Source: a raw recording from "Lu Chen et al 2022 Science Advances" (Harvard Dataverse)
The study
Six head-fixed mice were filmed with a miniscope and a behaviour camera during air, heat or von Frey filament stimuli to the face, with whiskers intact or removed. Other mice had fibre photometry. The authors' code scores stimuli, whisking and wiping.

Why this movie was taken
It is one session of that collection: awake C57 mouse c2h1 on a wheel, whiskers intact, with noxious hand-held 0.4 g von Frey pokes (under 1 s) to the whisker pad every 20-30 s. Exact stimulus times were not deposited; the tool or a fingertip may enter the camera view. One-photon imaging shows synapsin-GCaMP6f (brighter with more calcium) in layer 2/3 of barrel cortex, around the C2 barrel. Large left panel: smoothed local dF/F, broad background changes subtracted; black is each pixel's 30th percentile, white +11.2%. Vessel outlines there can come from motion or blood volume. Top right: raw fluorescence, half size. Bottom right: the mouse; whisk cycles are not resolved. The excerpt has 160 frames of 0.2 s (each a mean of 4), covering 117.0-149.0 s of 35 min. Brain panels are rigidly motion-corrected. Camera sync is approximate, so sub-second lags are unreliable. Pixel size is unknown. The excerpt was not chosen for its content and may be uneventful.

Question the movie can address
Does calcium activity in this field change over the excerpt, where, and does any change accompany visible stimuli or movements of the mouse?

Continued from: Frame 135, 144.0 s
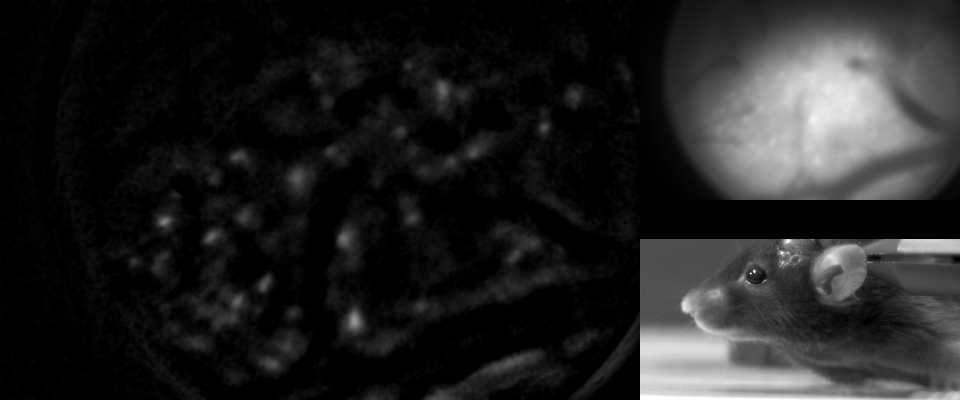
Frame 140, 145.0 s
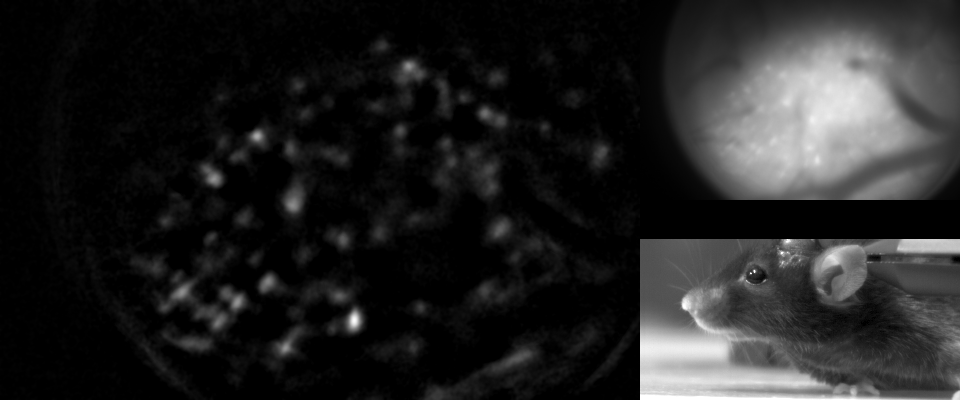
Layer 2/3 activity becomes more widely distributed as the mouse stops running. The neuron beside the lower vertical vessel stays bright and strengthens to 145.0 s, so it probably keeps spiking. A right-hand cell appears by 144.4 s and holds its level, upper-left cells climb from about 144.4 s, and an upper cell and a far-right one follow by 144.8 s. Meanwhile the left neuron that led at 144.0 s and two upper-right cells fade, so this is not a uniform surge.

The trunk settles, a forepaw is planted by 144.6 s and spread whiskers become distinct. Whisker feedback or lingering arousal may contribute. A faint haze ahead of the snout at 144.2 and 144.8 s may be a hand, but no contact is visible.

Upper-left brightening with crisper raw cell bodies also accompanied settling near 129.9 s. The vertical vessel's dark band recedes now, so returning focus or falling blood volume probably exaggerates the rises, particularly the spot sharpening along that vessel.

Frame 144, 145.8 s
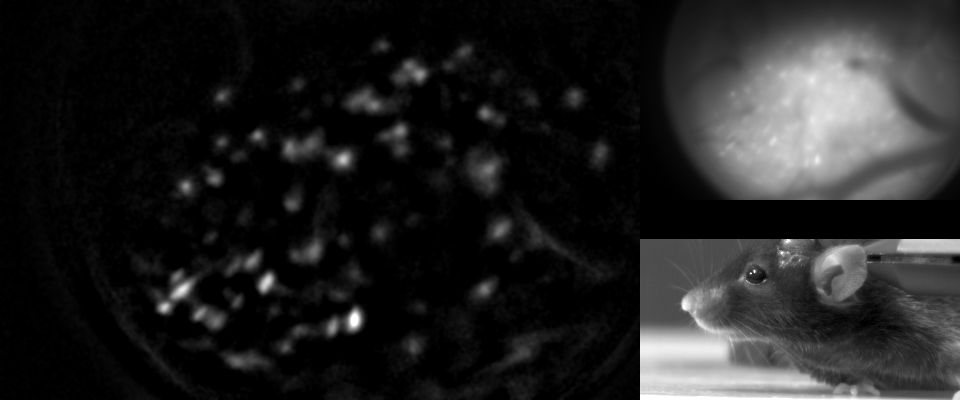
More layer 2/3 neurons become active after the run, while the mouse stands planted with whiskers spread and no tool at its face. The neuron beside the lower vertical vessel stays at the top of the range, and its left neighbour climbs steadily from about 145.2 to 145.8 s, as expected from continued spiking. Several lower-left cells ramp up too, and a new upper-left cell emerges only by 145.6 s. Meanwhile the left-of-centre neuron, two of the upper-left cells that had just risen and part of the lower-left group fade, so neighbours are not following one shared signal.

Across the upper field, however, several spots strengthen together between 145.2 and 145.4 s, as the right-hand vessel outline brightens. Raw cell bodies also look crisper, so returning focus probably exaggerates this step; it explains the staggered, divergent ramps less well. With posture steady, lingering arousal, unresolved whisking or ongoing cortical activity are the likeliest drivers.

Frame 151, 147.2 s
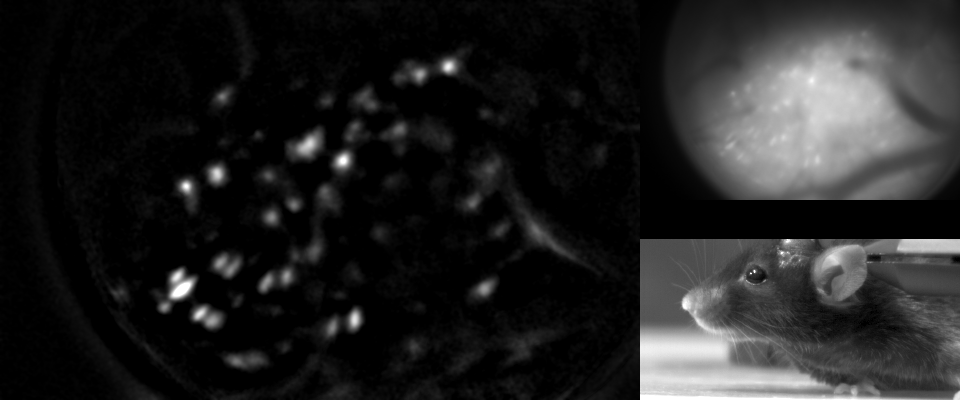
Layer 2/3 activity concentrates in the left field and at the upper edge while the mouse stays planted, whiskers spread, with nothing touching its face. Two neighbouring left neurons ramp at different times: the outer climbs from 145.8 s and levels off near 147.0 s, while the inner rises, more modestly, after 146.2 s. An upper-edge neuron climbs steadily through the whole interval to 147.2 s, and a new left-of-centre cell grows from about 146.4 s. Such ramps suggest calcium building through separate spike trains. Meanwhile the neuron beside the lower vertical vessel finally weakens, and many right-hand cells fade, as expected if firing slackens.

The right-hand and vertical vessels again become bright bands, as during the rest near 137.5 s. Blood volume falling after the run could explain this recurrence, but focus drift could too, and might help shift apparent activity leftward, since several cells change with the vessels between 146.4 and 146.8 s. Ongoing cortical firing or unresolved whisking remains likeliest.

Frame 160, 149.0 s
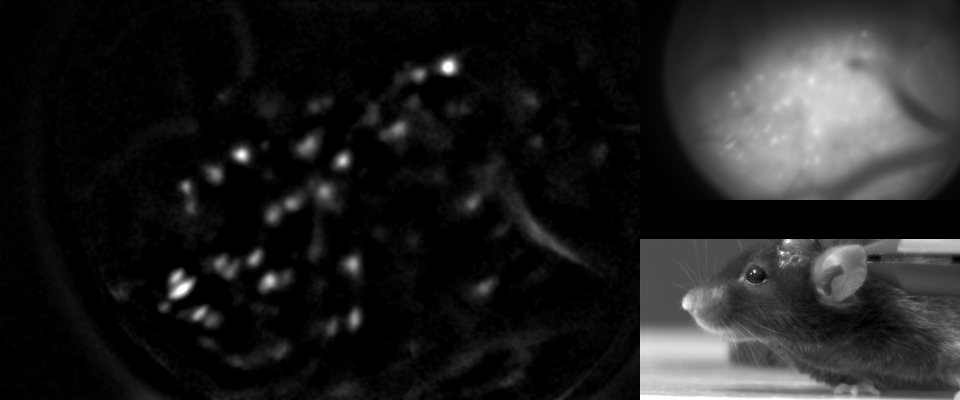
Layer 2/3 firing keeps passing between neighbouring left-field neurons while the mouse stands planted, with nothing touching its face. One neuron, barely visible at 147.8 s, climbs from 148.0 to 148.8 s and then eases slightly, while the two cells to its outer side fade. A close pair nearer the centre behaves differently: its inner member rises to about 148.4 s and then eases. A lower cell emerges from 147.8 s, and another farther right is still strengthening at 149.0 s. The upper-edge neuron and the brightest lower-left cells stay high, probably through repeated spiking. The snout shifts slightly at about 147.4-148.2 s and raw fluorescence rises by about 5% across the field, so whisking or arousal may have prompted these onsets. The right-hand vessel band changes little, so blood volume or focus explains them less well.

Across the excerpt, then, activity changed continually in small, shifting sets of cells, and persisted at rest. With both pokes fluorescence also rose across the whole field by roughly 15%, a change the background-subtracted local map cannot show. The second rise began before visible contact and smaller ones occurred without any, so two pokes, each followed by running, cannot separate touch, pain, movement and arousal.

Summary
Barrel cortex layer 2/3 receives whisker-pad signals through thalamus and layer 4. From other work, its excitatory cells fire sparsely under strong inhibition. Here synapsin-GCaMP6f reports calcium entering neurons as they spike.

Small, shifting sets of cells were active throughout. Several already stood above baseline at 117.0 s, before any visible contact. A filament touched the snout at about 120.2-121.2 s. Two left-field neurons rose from about 119.8-120.0 s as it arrived; the mouse moved from 121.0 s, and raw fluorescence then rose across the whole field, peaking near 122.6 s. During stepping (about 121-129 s) activity moved among left, central, upper and right-hand neurons, and one far-left cell stayed bright from about 126 s. As the mouse settled, neighbouring left neurons rose in staggered order (129.9-133.5 s), activity shifted toward the upper right by 137.5 s, and the field was quietest near 140 s. A second poke (about 140.9-141.8 s) preceded a run. Fluorescence again rose across the field, starting near 140.3 s as the filament came into view, with selective upper-left and upper-right rises. After the run, many cells brightened as the mouse stopped (144.6-145.8 s), and activity then concentrated in the left field and upper edge by 149.0 s. Focus shifts and blood-volume changes probably exaggerated some of these changes.

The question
The movie answers this partly. Calcium-dependent fluorescence clearly changes, on two scales. Scattered cells come and go: compare 117.0, 125.5, 131.7, 144.0 and 149.0 s. The left cluster at 131.7 s formed with posture steady and no contact, so visible stimuli or body movements are not required.

The whole field also brightens. Raw fluorescence rose by roughly 15% around each poke and the run that followed, and by 4-5% after small snout movements at rest (136-137 and 147.5-148.2 s). The local map removes such broad changes, and much of the dimming it shows just after each poke is cells losing contrast against a brighter surround. The field-wide rise goes with movement: the first began after the mouse moved, the second after a snout movement and before visible skin contact. It could combine neuropil calcium with blood-volume, focus or motion effects.

Two pokes, both accompanied by movement, with approximate sync and unresolved whisking, cannot separate touch, nociception, movement, arousal and chance. Stimulus responses in particular cells remain possible but unproven.

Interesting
1. Field-wide brightening accompanied both runs and, more weakly, snout movements at rest. Layer 2/3 of barrel cortex is known to become more active with running [PMC6565743], so a movement or arousal signal is plausible. Confidence that the brightness changed is high; that it is neural, moderate, because GFP alone brightens slightly at running onset in other cortex [PMC12119086]. The vertical vessel also darkened relative to its surround during movement (123.8, 144.0 s) and recovered at rest, as dilation could produce. A calcium-insensitive reference channel, with whisker and wheel tracking, would separate these.

2. Left-field neurons became prominent after both bouts of movement (129.9-131.7 and 145.0-149.0 s). This could reflect a network state that favours local firing at rest. The cell bodies brightened more than their surroundings in the raw image, but it also sharpened as the mouse settled. Confidence is low, with only two bouts. Two-photon imaging with pupil measurement over many bouts would test it.

3. Some neurons stayed bright for seconds, including the far-left cell (126-130 s) and a left cell (about 133.5-140 s), while others faded. They may fire persistently, perhaps as a distinct cell type or through recurrent excitation. Renewed firing is moderately likely; the cause is unknown. Targeted recordings with cell-type labels would test it.

